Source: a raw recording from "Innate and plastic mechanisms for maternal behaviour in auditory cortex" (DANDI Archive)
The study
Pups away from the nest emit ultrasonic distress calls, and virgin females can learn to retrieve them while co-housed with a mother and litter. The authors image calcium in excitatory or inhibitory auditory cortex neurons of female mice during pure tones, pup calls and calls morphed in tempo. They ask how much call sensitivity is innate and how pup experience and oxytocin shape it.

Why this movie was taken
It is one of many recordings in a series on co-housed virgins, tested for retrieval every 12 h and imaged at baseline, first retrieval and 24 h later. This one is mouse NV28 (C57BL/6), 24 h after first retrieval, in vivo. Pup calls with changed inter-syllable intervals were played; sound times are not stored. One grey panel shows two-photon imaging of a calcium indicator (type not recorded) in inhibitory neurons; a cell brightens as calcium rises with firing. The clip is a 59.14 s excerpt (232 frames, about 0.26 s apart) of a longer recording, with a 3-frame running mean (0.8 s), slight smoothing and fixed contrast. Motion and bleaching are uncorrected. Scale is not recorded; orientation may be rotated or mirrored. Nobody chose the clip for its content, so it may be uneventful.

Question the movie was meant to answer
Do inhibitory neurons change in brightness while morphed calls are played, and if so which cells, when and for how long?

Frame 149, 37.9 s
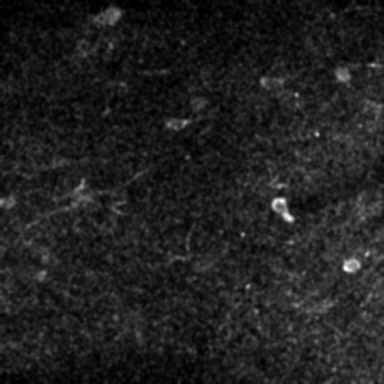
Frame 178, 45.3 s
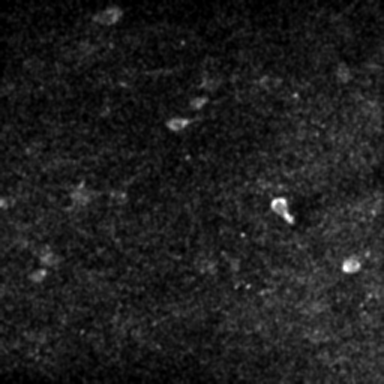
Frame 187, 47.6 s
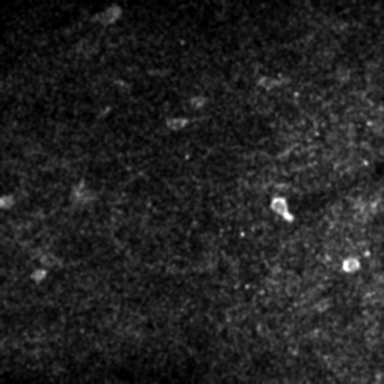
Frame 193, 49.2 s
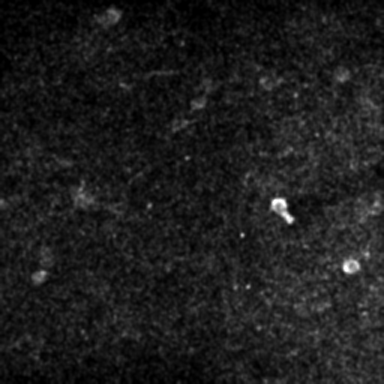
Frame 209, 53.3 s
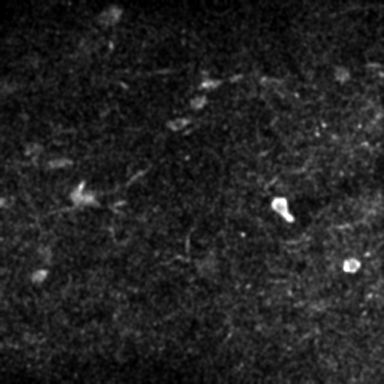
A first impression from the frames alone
The same set of soma and neurites reappears about 15 s apart, as a reproducible ensemble. Seen: at 37.9 to 38.7 s the multipolar soma, a straight oblique process, small forked neurites beside it and a branched neurite further away light together. Nearly the same set returns at 52.2 to 53.3 s, and part of it near 43.3 to 43.8 s. Fixed points are near normal strength at the main peaks. Inference: either one cell's dendritic tree fills with calcium, or several cells share a specific input. If morphs were played at about 5 s spacing, a repeat after three intervals could be selectivity for one tempo, but that is a guess from two strong events.

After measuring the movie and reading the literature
Same inhibitory neurites relight; not clearly call-specific
In one mouse's auditory cortex the same inhibitory cell body and fine branches lit together twice, about 15 seconds apart, while pup calls were played, and the branches also brightened repeatedly during plain tones, so the repeat gives no support for selectivity for one call tempo.

Limits first: sound times, running, a z-stack and the full recording are missing, so sound-locking, arousal and ownership of the neurites are untested. This is one field in one mouse.

The first reader saw correctly. At about 38 s a multipolar inhibitory neuron, an oblique process, small forks, a branched neurite and a tapered cell brighten together; part returns at 43 s and a larger version at 53 s. With pixels chosen from the first event alone, 4 of 4 named members return at 53 s but only 1 of 4 clearly at 43 s; a control slot has none. A neurite-only mask passes a scan-corrected threshold at both later events, and marginally at three earlier moments.

Membership varies. A bipolar and a flat cell join only at 53 s, the tapered cell also fires alone, and whole-window pattern correlations are low. This is a recurring core, not a fixed unit.

Could the processing have made it? The three-frame mean and smoothing can blur events over about a second and merge neighbouring pixels, but cannot recreate the same shape 57 frames later. A single optical plane can superimpose cells and hide connections. The 59 s excerpt leaves few events. Drift was about a pixel and inert puncta were steady; the 53 s event has a raised focus index (z 2.3), so a small focus contribution remains possible.

The same field was recorded during pure tones (static r=0.96). There the neurite mask rises in 7 scan-corrected windows, and pixels chosen from tones rise at all three call events. By eye the set is visible at frames 218 and 226-232. But single structures are weak there (1-2 of 7 per window), the late event fails the close-baseline scan, and the tone event does not resemble the 53 s event (0.08). So the neurites are not exclusive to calls; the whole set repeating in tones is not shown.

The three-interval tempo idea gets no support: on an inferred 5.1 s grid, 2 of 4 same-position slots respond, and another position responds too. Random order would escape this test, so tempo preference is unlikely rather than refuted.

The oblique process and forks may be dendrites of the multipolar cell; the branched neurite may belong to a hazy neighbour, and the tapered cell is separate. Shared input to several cells fits best, about 65%. Nearest known is PMC6557841, synchronised interneurons in visual cortex; branch-wide interneuron dendrite signals are known too (PMC6428725). The source paper was unreadable. A real, ordinary example.

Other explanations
1. One cell's dendritic tree. Best for oblique and forks (coupling to the soma 0.64, 0.76 in calls), about 55% for those. As the whole account about 10%: the tapered soma is separate and fires alone, and the branched neurite ends beside a co-active hazy soma (0.48, 0.58) that may own it. Needs a z-stack; not runnable.

2. Selectivity for one tempo. About 10%. The needed stimulus alignment cannot be run. A 20-frame (5.1 s) sound grid is plausible: brightness rhythm p=0.014 here, 0.002 in tones, 0.003 in rec_15980544, but 0.066, 0.18 and 0.75 in the other three. On that grid the neurite mask rises at slots 147, 167 and 207 (z 10.4, 5.1, 4.7), not at 27 or 87, the same position in a three-sound cycle as 147 and 207 (-0.6, -1.4). So 2 of 4 same-position slots respond and a different position (167) responds too. This fails only for a strict cycle; random order remains possible. Tone responses do not exclude graded tempo preference.

3. Arousal or movement. About 35% as main driver, overlapping with the best explanation; strong events cluster after f145. Not testable.

4. Focus or motion. About 5% for E1/E2, 15% as a contribution to E3 (index z +2.3).

5. Neuropil. About 5%; survives local rings and regression, although neuropil itself is raised at all three events (z 0.8, 1.0, 1.3).

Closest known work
Nearest: PMC6557841 (opened in part). Mouse V1; PV and VIP interneurons and one SST subgroup are highly synchronised with same-type neighbours. Same: co-active local inhibitory cells. Differs: visual cortex, identified subtypes, somata, running recorded.

PMC6428725 (opened in part): CA1 interneuron dendrites show large branch-wide transients synchronous with the soma, spreading ones dominant in locomotion. Same: soma and processes together. Differs: hippocampus, dendrites traced to soma, no sound.

PMC10499203 (opened in part): auditory cortex ensembles jointly encode sound and running speed. Differs: imaged excitatory cells.

PMC4697675 (opened): meeting abstract on discrete recurring auditory cortex states. Differs: model, no interneuron neurites.

PMC4460767: seen in search only, not opened.

Left as new: one unreplicated example in auditory cortex of an inhibitory soma-and-neurite set recurring in calls, with its neurite pixels also active in tones.

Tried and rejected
- Strict three-slot cycle: responses at 2 of 4 same-position slots and at another position.
- My earlier statement that the pattern is silent before f145: dropped, since three marginal scan-corrected windows occur at f34, f63, f95.
- My earlier statement that the whole set relights in tones: narrowed to neurite pixels as a mask.
- Whole-window correlation: E1-E3 residual 0.20 versus null maximum 0.235; inconclusive, replaced by held-out masks.
- Focus and drift as cause: rejected for E1/E2, partly open for E3.
- Left process as a firm member: 0.06 in calls, 0.41 in tones; undecided.
- 20-frame rhythm as proof of sound timing: three of six movies.
- On the tone movie's guessed grid the mask rises at 1 of 11 slots (f214), so tone events are not shown to be sound-locked.
- rec_15980832: different field.

